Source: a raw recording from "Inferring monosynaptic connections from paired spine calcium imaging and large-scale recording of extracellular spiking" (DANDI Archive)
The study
Neurons from embryonic Wistar rat cortex are grown on high-density microelectrode arrays. Calcium in dendrites and spines is imaged while about 1,000 electrodes record spiking across the network. The collection was made to ask whether the neuron driving a given spine can be identified by matching the spine's calcium signal to recorded spike trains.

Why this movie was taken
It is one recording of many (culture 3278), not chosen for what it shows. Activity is spontaneous; no stimulus or drug is recorded. One plane was imaged by spinning-disk confocal at 9.8 frames/s with an unnamed fluorescent calcium indicator (brighter when calcium rises). Left: fluorescence, fixed contrast, gamma 0.6. Right: same field as dF/F against each pixel's 25th percentile in the clip, from -2.8% (black) to +35.4% (white). The clip is an excerpt of 160 frames, 0 to 48.79 s, each averaging three raw frames (about 0.3 s), with pixels binned 2x2, so brief events and fine spines may be blurred. Motion and bleaching are uncorrected; camera offset makes dF/F an underestimate. Scale is not recorded. The 101 units recorded simultaneously need not be the cells in view.

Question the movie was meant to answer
Where and when does calcium change in these cells and their processes during spontaneous activity, and does it relate to the network's recorded spiking?

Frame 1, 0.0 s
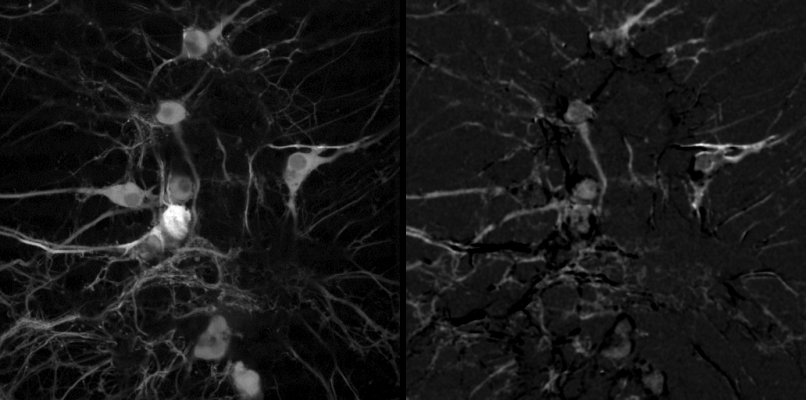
These are rat cortical neurons that have grown into a network of cell bodies, branching dendrites and fine neurites over the electrode array. When a neuron fires, voltage-gated channels let calcium into its soma and dendrites. Glutamate arriving at a spine admits calcium locally, mainly through NMDA receptors. A whole-cell rise would therefore suggest spiking, while a rise confined to one spine or branch would suggest synaptic input. The recording asks when such rises occur without stimulation, and whether they match spikes on the array.

At the start the network looks mostly quiet. Several somata and their dendrites are visible at resting fluorescence, and some have a dimmer round nucleus, which fits a mainly cytosolic indicator. One soma in the central cluster is far brighter. It may hold more indicator or have chronically high calcium, and brightness alone cannot separate these.

Modest dF/F appears in the thick dendrite descending from the upper-central neuron, in central somata and in processes of the neuron to their right. Some of this could be the tail of earlier activity, but bleaching would also raise early values. The paired bright and black edges along other dendrites point to slight displacement, so I would not read them as calcium changes.

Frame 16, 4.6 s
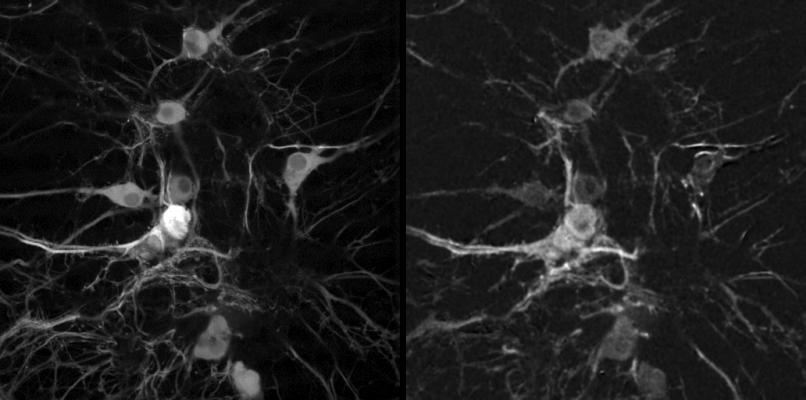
The central cluster goes through a run of calcium elevations, most likely repeated bouts of spiking. The brightest soma, the cell beside it and their dendrites peak at 0.6 s, fall nearly to baseline by 1.2 s, return near 1.5 and 2.1 s, sink again around 3.1 s and reach their highest level at 4.6 s. The array recorded network firing peaks at 0.4, 1.5, 2.4 and 4.3 s, so these rises probably follow population spiking. Calcium enters through voltage-gated channels as spikes invade the dendrites, then is pumped out. In the bright soma the perinuclear rim exceeds the nuclear centre at the peaks. The nuclear envelope hardly slows calcium in hippocampal neurons (PMC1950097), so diffusion distance may explain this.

Participation is uneven. The soma just above joins the early bouts but only weakly the last, as does the dendrite descending past it from the upper-central neuron. A second dendrite, ascending from the cluster to branch beside the upper-central soma, rises fully with the cluster. The left-hand neuron changes only modestly. Small puncta light along the right-hand neuron's descending dendrite at 4.6 s; they could be spines or passing boutons.

The black bands at 0.0 s fade as an early displacement settles, so I trust the later bouts more than the first.

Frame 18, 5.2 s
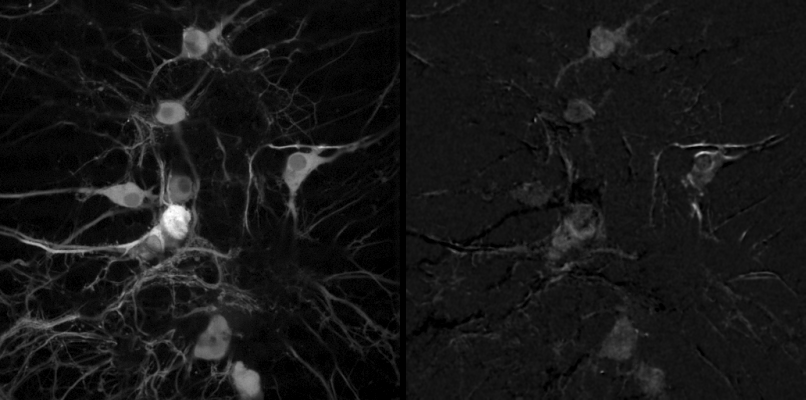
The active cluster is clearing the calcium from its last elevation, and no new bout is evident. The bright soma, the cell beside it and their dendrites dim together by 4.9 s, probably through extrusion and sequestration after spiking slowed or stopped. By 5.2 s the dendrites are near baseline while both somata keep a weak residue of about 5%. Thin processes generally clear calcium faster because they have more membrane per volume, which may explain the lag. Dark bands now flank the dendrites, but neighbouring quiet cells do not jump at this step. Slow drift against the baseline probably becomes visible once the calcium signal has gone.

The ascending dendrite was clearly raised at 4.6 s and falls alongside the cluster, as expected if it belongs to one of its cells. The soma above drops slightly below its floor. The top and lower somata change little, and the right-hand neuron keeps an edge-like signal, which fits the same drift rather than sustained calcium.

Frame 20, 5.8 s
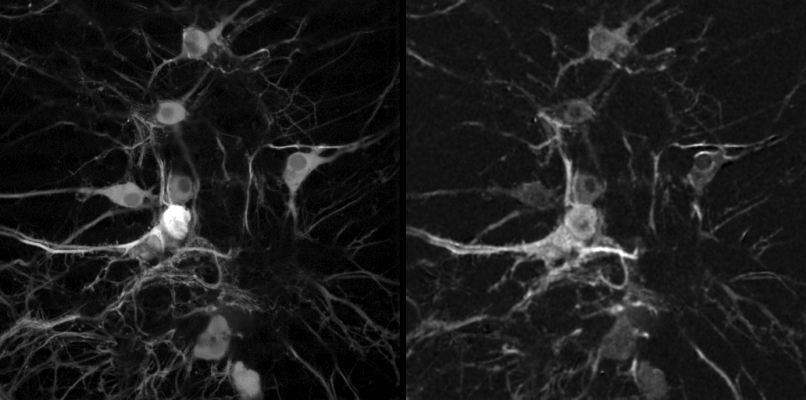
A new calcium elevation now sweeps through the network within about one frame, probably a synchronous burst of spiking. Between 5.5 and 5.8 s the bright soma, the cell beside it, their dendrites on both sides and the ascending dendrite rise together. So do a looping neurite and many fine processes below and to the lower right. The array recorded a network firing peak at 5.7 s, 141 spikes per 0.25 s against a median of 37, which supports a population event. Recurrent excitation would explain such near-simultaneous recruitment, though 0.3 s sampling cannot show who fired first.

The left dendrite rises from 3 to 20% and the looping neurite's stem from 7 to 31%, more than the somata. This is expected where channel-bearing membrane encloses little volume (modelled in PMC4107854). The soma above the bright one brightens around a darker nucleus, consistent with calcium entering the cytoplasm first. The left-hand soma hardly joins, and the right-hand neuron changes little, so recruitment remains selective.

The dark bands disappear in the same step, but the quiet cells show no matching displacement, so the calcium rise itself probably fills those processes.

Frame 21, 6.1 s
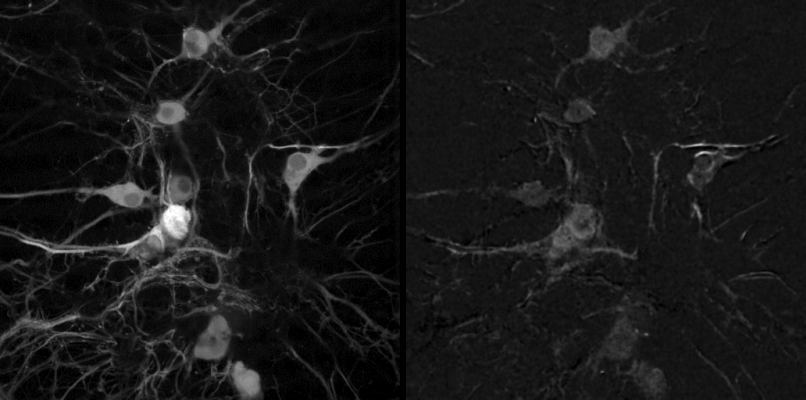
The broad elevation is collapsing within one frame, as expected if the burst was brief and calcium is now being pumped out, buffered and taken into stores. By 6.1 s the ascending dendrite and the processes on both sides of the cluster keep only a weak signal, while the looping neurite and many fine processes are near baseline. The bright soma and the cell beside it dim but retain more than most neurites, again consistent with slower clearance from a larger volume. The soma above loses its cytoplasmic ring almost completely. The left-hand soma and right-hand neuron barely change.

The fall is fast but graded by compartment: the loop of the looping neurite loses about 90% of its signal, the left and ascending dendrites nearly 80%, and the bright soma about 60%. Quiet cells do not jump sideways, and another culture in this dataset loses most of its signal just as quickly after a burst. Brief spiking followed by rapid removal therefore seems sufficient, although a small local focus change cannot be excluded. Dark edges return along many processes because slow drift is no longer masked by calcium.

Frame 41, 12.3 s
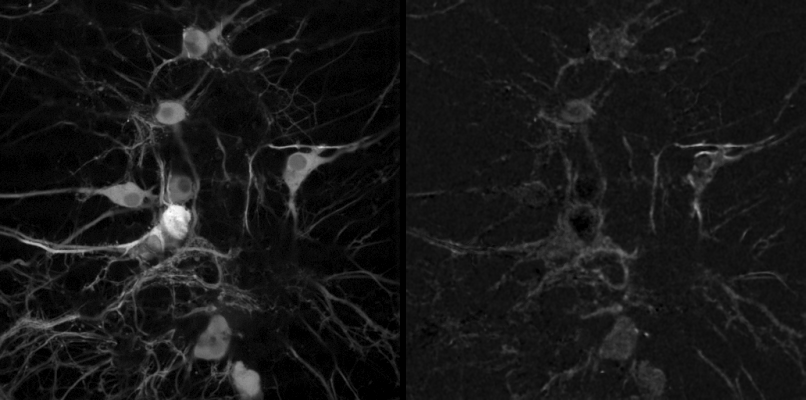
The central cluster fires through further probable bouts, falls into a quiet phase, then reactivates only in flickers. At 6.4 and 7.1 s the bright soma, the cell beside it, their dendrites and the ascending dendrite are raised again, the first close to a network firing peak. By 8.3 s the bright soma, the soma above and many connected dendrites are below their usual floor. That floor is the 25th percentile, so in often-active cells it probably includes residual calcium, which a pause lets them clear. In other cultures network bursts are followed by depressed activity (PMC6554329); synaptic depression, afterhyperpolarization or inhibition could act here, but none is measured.

During the pause dendrites rise weakly near 8.9, 9.5, 11.4 and 12.3 s. The cell beside the bright soma brightens by itself, most clearly at 11.4 s, while the bright soma stays below its floor, so these neighbours can be active separately. The looping neurite rises at 11.4 s, empties by 12.0 s and returns at 12.3 s, just after a network firing peak. The bright soma then regains a rim while its centre stays low, either calcium arriving from outside the nucleus or signal in processes around it.

The dark signal fills whole processes and largely spares the top and right-hand neurons, which favours low calcium over displacement.

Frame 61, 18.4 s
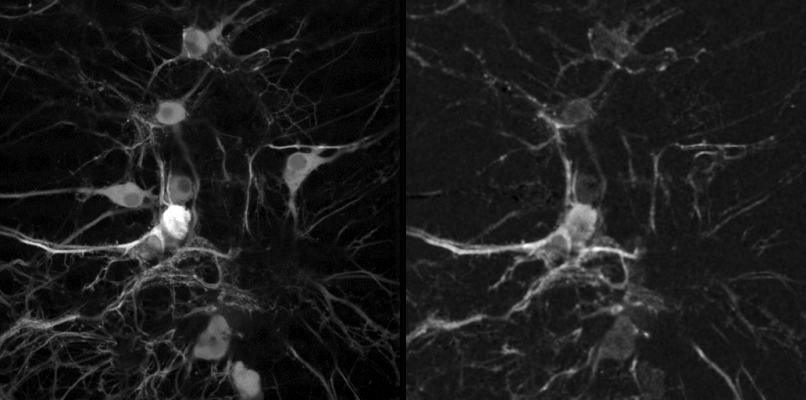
Two neighbouring neurons now fire sometimes apart and sometimes together. At 13.8 s, just after a network firing peak, the bright soma, the cell beside it and their dendrites rise while the soma above barely responds. At 15.3 s the pattern reverses: the soma above brightens around its nucleus together with an oblique dendrite running down and left, probably spikes invading that cell's own arbor. The bright soma stays near or below its floor and the cluster dendrites rise only weakly. A weaker return of the soma above follows at 16.3 s, again without the bright soma. At 17.2 s both somata, the oblique dendrite and the looping neurite rise together, so the two cells share drive only part of the time.

All are at or below baseline by 17.8 s. By 18.4 s the bright soma, the cell beside it, their left and right dendrites, the ascending dendrite and processes below are strongly raised, the left dendrite by about 21%. The array recorded a peak of 194 spikes per 0.25 s at 18.2 s, so this is probably an intense population burst. The bright soma's centre fills too, so calcium had time to reach the nucleus. The soma above and left-hand soma barely join. Recovery of depressed synapses during the preceding quiet might have strengthened the burst, but this is a guess.

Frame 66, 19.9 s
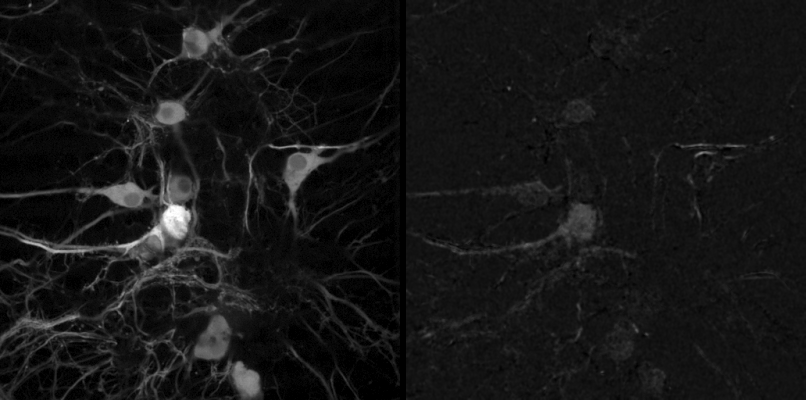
The central neurons clear one bout, fire a second, smaller one, and clear that too. By 18.7 s the dendrites on both sides of the cluster and separate ones at lower right have lost roughly two-thirds to four-fifths of their signal, while the bright soma has lost about half. Extrusion after a brief burst would produce this thin-before-thick order. The bright soma then holds a residue through 19.3 s, centre included, and its left dendrite keeps about 5%.

At 19.6 s the same cells and dendrites rise again, the left dendrite to about 13%, as the array records another network firing peak. A second short burst is therefore likely. By 19.9 s the dendrites are nearly empty and the bright soma keeps about 7%. Neighbouring quiet cells do not jump during these steps, so rapid entry and removal of calcium can account for them without a focus change.

The left-hand neuron follows a slightly different course. Its soma and long process climb by only 1 to 3%, reaching a maximum at 19.6 s, and remain faintly raised at 19.9 s as the others dim. This may be weak activity of its own, though light from overlapping neurites could mimic so small a change.

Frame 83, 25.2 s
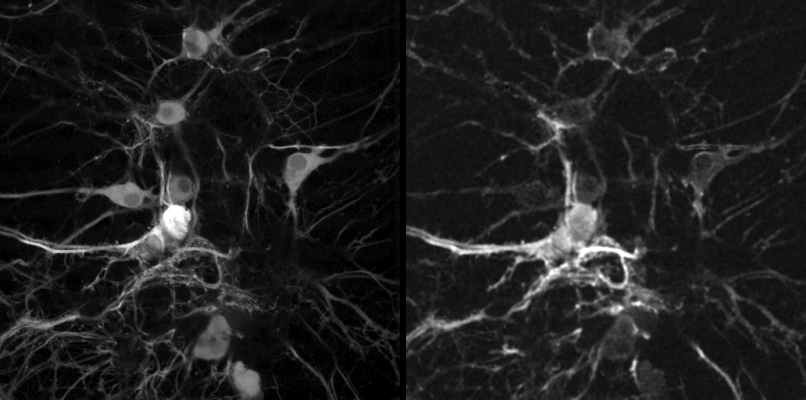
The network enters its broadest calcium elevation so far, probably a strong synchronous burst. The central cluster first goes through weak bouts near 20.9 and 22.4 s, then a low that leaves the bright soma and the soma above below their floors at 23.3 s. Activity then builds in separate steps: the looping neurite and dendrites rise at 23.6 s, the whole cluster is high at 24.2 s, and nearly everything clears by 24.9 s. At 25.2 s the burst arrives, lifting the left dendrite from 3 to 27%. The array recorded firing peaks at 24.1 and 25.1 s, 185 and 256 spikes per 0.25 s, matching the last two steps. The bright soma's rim again leads its centre at 25.2 s, as expected if fresh calcium enters the cytoplasm first.

Recruitment then widens to the looping neurite, lower processes, top neuron's dendrites and a weak cytoplasmic ring in the right-hand neuron, so that cell is not merely showing edge displacement. The left-hand soma still barely joins. The ascending dendrite branches beside the upper-central soma, which stays weak; those branches rise and fall with the cluster, so they probably belong to it.

A thin, beaded neurite beneath the top soma lights at 22.4 s and outlasts the cluster's weak bout at 22.7 s without that soma, probably an axon from another cell firing.

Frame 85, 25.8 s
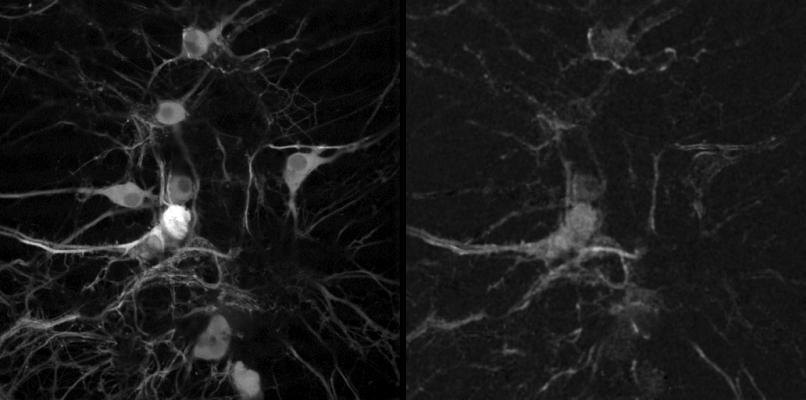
The broad burst is ending, and the central neurons are clearing its calcium in two steps. By 25.5 s the left dendrite, the ascending dendrite and the lower processes are already dimmer, while the bright soma's centre catches up with its rim and the soma above brightens slightly. Dendritic calcium entry has probably slowed or stopped while calcium still equilibrates into the nucleus, a sequence that supports a real burst. The thick part of the looping neurite stays near its peak, so its own activity may have lasted longer.

By 25.8 s signal falls sharply almost everywhere, but the bright soma, the cell beside it, their left dendrite and the looping neurite remain moderately raised. Both central somata now look nearly uniform, consistent with residual calcium shared between cytoplasm and nucleus. Dendrites lose about half or more of their signal in this step and the bright soma about two-fifths, again faster from thinner compartments.

The right-hand neuron's weak ring fades with the burst, leaving the striped edges that slow drift gives it. The cell does not jump in this step, so its brief, weak recruitment remains plausible.

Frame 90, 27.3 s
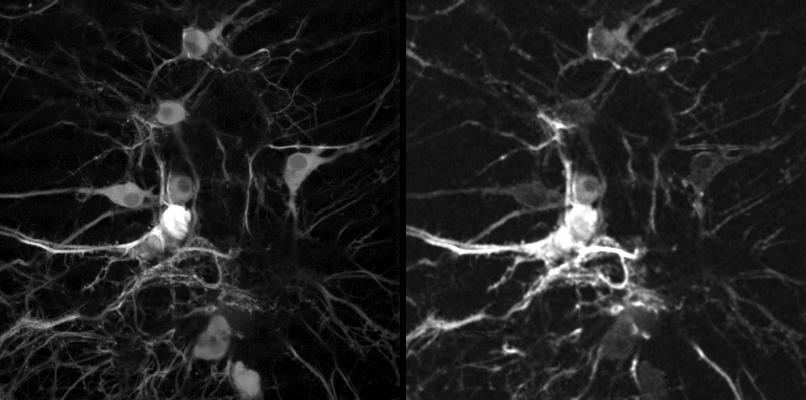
The central neurons probably fire two further bouts about 1.2 s apart, so the burst looks more like a repeating train than one event that had ended by 25.8 s. The bright soma, the cell beside it and their dendrites rise at 26.1 s, stay high at 26.4 s, sink through 27.0 s, then jump to a stronger peak at 27.3 s. The array recorded network firing peaks at 25.9 and 27.2 s, so both bouts are probably population bursts. As each begins, fresh calcium appears in the bright soma's rim as well as its centre, and the two even out between bouts. Recurrent excitation could restart firing before calcium has cleared.

The soma above and its oblique dendrite are strong at 26.1 and 26.4 s and are no stronger at 27.3 s, although the cluster is. That difference favours cell-specific spiking.

The top neuron is now recruited: its soma rises from baseline at 24.9 s to about 8% by 26.4 s and holds most of it through the trough, while its dendrites brighten. Between bouts the left dendrite falls by about half at 26.7 s and the bright soma by a third, as expected from faster clearance of thin processes. The left-hand soma gains only 3 to 4% at 26.1 and 27.3 s, in step with network firing, so weak recruitment or overlying neurites could explain it.

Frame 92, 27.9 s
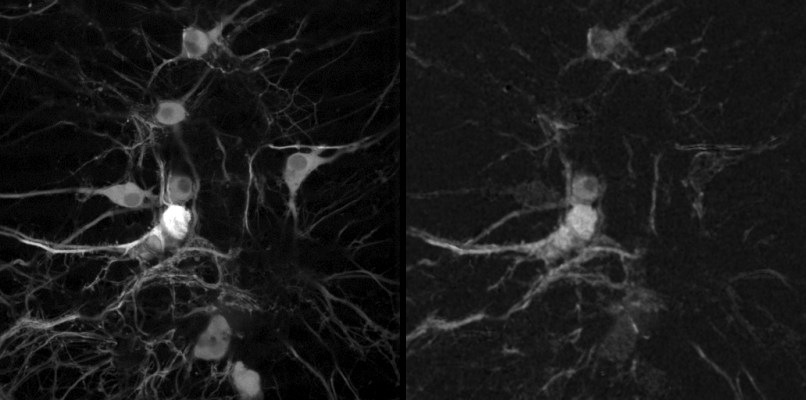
The central neurons are clearing calcium after the second bout, with no new firing evident. The decline is graded: the loop of the looping neurite and the fine lower processes lose much of their signal by 27.6 s, about two-thirds in the loop, while the left dendrite, the bright soma and the cell beside it fade more gradually through 27.9 s. This thin-before-thick order fits extrusion limited by membrane area per volume. The bright soma hardly dims by 27.6 s and its rim and centre are already nearly level, as expected once entry slows and cytoplasm and nucleus equilibrate.

Because the looping neurite now empties early, its persistence at 25.5 s more likely reflected continued calcium entry than slow clearance. The soma above loses about a quarter of its signal and then holds, keeping a darker nucleus. The top soma stays raised, so its calcium outlasts the bout.

The left-hand soma's faint signal fades only slightly across both steps; weak activity is possible. Striped edges on the right-hand neuron reflect slow drift and do not change abruptly here, so the graded loss in the cluster is probably calcium removal.

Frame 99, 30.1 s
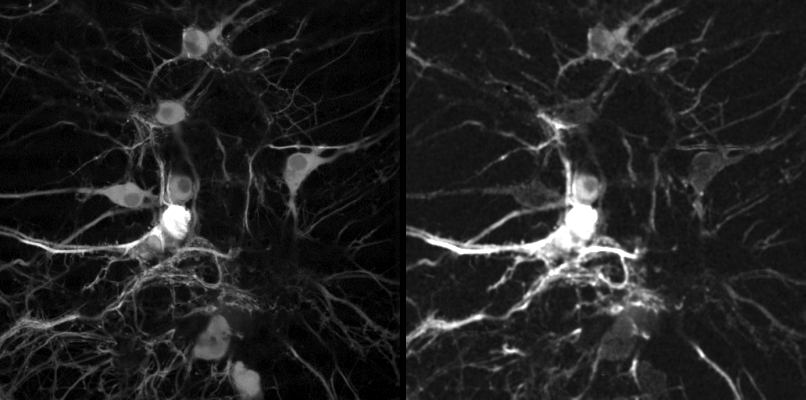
The central neurons keep bursting in a train, with bouts near 28.2, 28.8 and 30.1 s, so the timing is irregular rather than fixed at 1.2 s. Each follows or coincides with a recorded network firing peak, the last being the largest of the recording so far at 287 spikes per 0.25 s. After each of the first two, calcium falls, and by 29.5 s the bright soma and its dendrites are back near their 27.9 s level. Clearance is thus roughly keeping pace with entry, leaving a residue that does not build up.

The bouts recruit compartments slightly differently. At 28.8 s the bright soma and the soma above both sit a little above their 28.2 s level, while the branches atop the ascending dendrite and the looping neurite are no stronger, as expected if slow somata sum successive bouts and fast processes do not. At 29.8 s the looping neurite's stem recovers from 9 to 24% and the bright soma also rises, so the next burst is already under way. By 30.1 s the cluster, looping neurite, lower processes and lower-right neurite are all high, the strongest synchronous burst so far, probably spread by recurrent excitation. The top soma reaches about 11%, whereas the left-hand and right-hand somata gain little.

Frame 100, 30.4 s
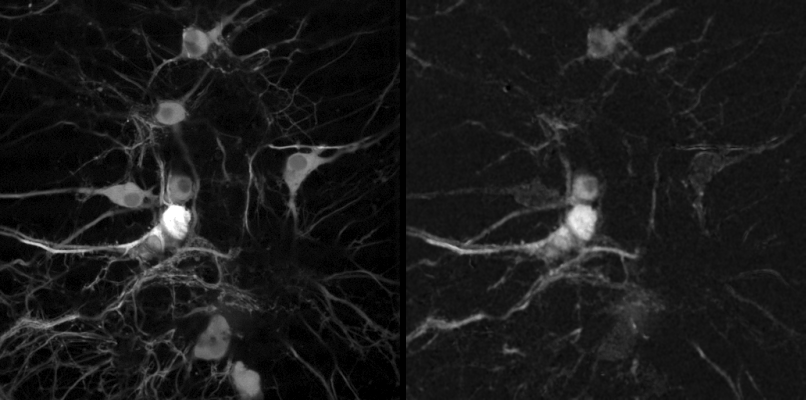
The network's strong burst is already subsiding, and the central neurons are clearing calcium unevenly. The loop of the looping neurite, the ascending dendrite with its upper branches, and the fine lower-right processes lose about two-thirds to three-quarters of their signal by 30.4 s. The bright soma stays well raised, losing a quarter or less, and the left dendrite, the cell beside the bright soma and the looping neurite's thick stem keep moderate signal. This again fits faster extrusion from thin processes, although the fairly thick ascending dendrite falls further than the left one, so geometry alone may not explain the pattern.

The bright soma is now nearly even from rim to centre. The soma above dims mainly in its cytoplasm, toward the level of its darker nucleus, as expected once entry slows. The residue in the bright soma supports a real burst at 30.1 s, although saturation then hides its true peak. The left-hand soma barely changes and the top soma keeps most of its rise, which argues against field-wide dimming. Quiet cells also hold their position, so the rapid dendritic drop is probably removal of calcium after a brief burst.

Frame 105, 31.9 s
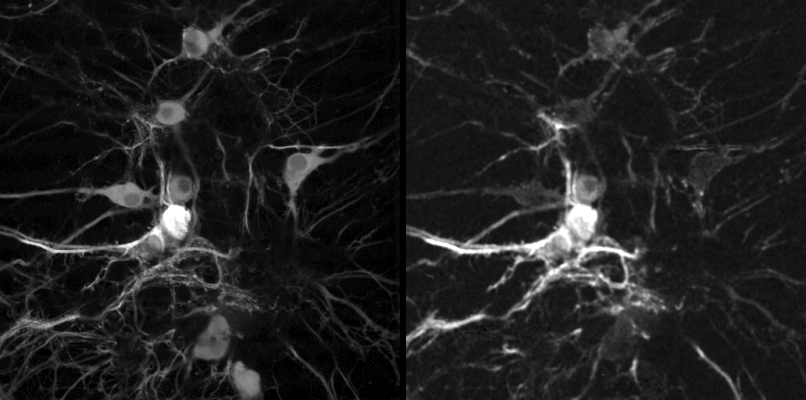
The central neurons nearly clear their calcium, then join another strong burst, so the train continues after a short lull. A small rebound at 30.7 s, with a minor network firing peak, lifts the left and ascending dendrites and the cytoplasm of the soma above, then fades. By 31.3 s the dendrites are near baseline, while the bright soma, the cell beside it and the soma above keep an even residue, as expected if somata clear last.

At 31.6 s the left and ascending dendrites and the looping neurite weakly reappear while the bright soma holds steady, probably early dendritic entry just before the burst; the array's next firing peak is at 31.7 s. By 31.9 s the left and ascending dendrites, looping neurite and lower processes are strongly raised, with fresh rims on the bright soma and the cell beside it, probably from synchronous spiking driven by recurrent excitation. The soma above about doubles but remains slightly below its 30.7 s level, whereas the dendrites far exceed theirs, so recruitment differs between neighbours. The top neuron's dendrites brighten and its soma gains about 3%, which fits modest recruitment of that cell.

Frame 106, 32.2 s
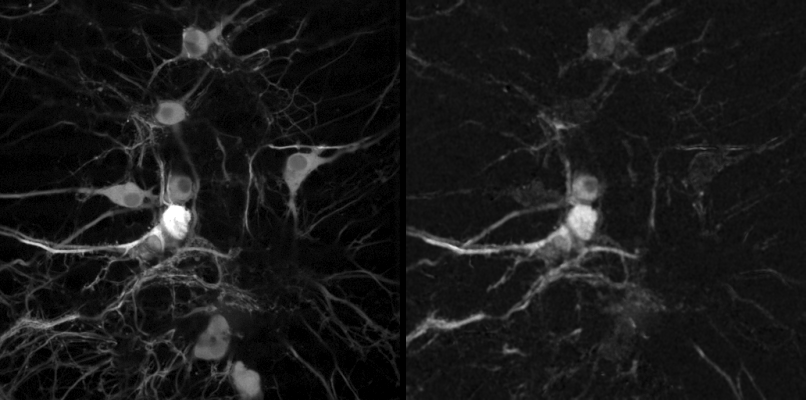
The network's burst is ending, and the central neurons are clearing calcium from thin processes first. By 32.2 s the ascending dendrite and its upper branches, the loop of the looping neurite and the fine lower processes have lost well over half of their signal. The left dendrite and the looping neurite's thick stem stay moderately raised. The bright soma loses only about a fifth and is nearly even across its nucleus, and the cell beside it loses most of its rim, as expected once calcium entry slows.

The soma above loses least of all in its cytoplasm, about a tenth, and still shows a darker nucleus. Its oblique dendrite gives up about a third, less than most neurites. This cell may have kept firing a little longer, or may simply clear calcium more slowly than its neighbours.

Such unequal losses argue against field-wide dimming. Quiet neurons hold their position through this step, so rapid extrusion after a short burst probably explains the drop in fine processes at lower right as well.

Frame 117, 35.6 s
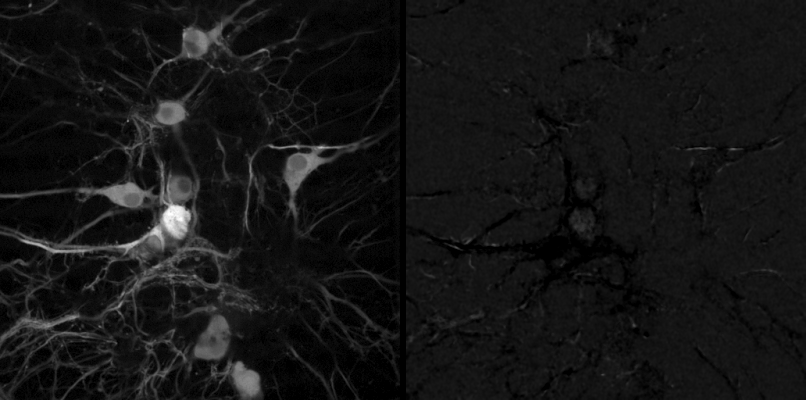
The burst train continues, then gives way to a pause in which dendrites clear calcium below their usual floor. The looping neurite and lower processes recover from 32.8 s and peak at 33.1 s, with a network firing peak at 32.8 s, so the 32.2 s dimming was only a gap. By 33.4 s the soma above and its oblique dendrite are at their strongest while the cluster already fades. At 34.4 s that soma and dendrite, the bright soma and the left dendrite rebound but the looping neurite stays low, supporting partly independent firing. By 35.0 s the oblique dendrite is nearly empty and its soma almost even. At 35.6 s dendrites are dark across their width while both somata keep a faint residue, as expected from slower somatic clearance. Quiet cells do not jump here, so the low is probably a real pause.

Small puncta light along the right-hand neuron's descending dendrite at 32.8 to 33.4 s, then fade, while its soma barely changes. They rise with the network burst, so they may be active spines, or boutons of passing axons. The top soma climbs to about 10% at 33.4 s, then declines slowly. The beaded neurite beneath it rises slightly again at 35.0 s as that soma fades and most dendrites are low, suggesting a separate axon.

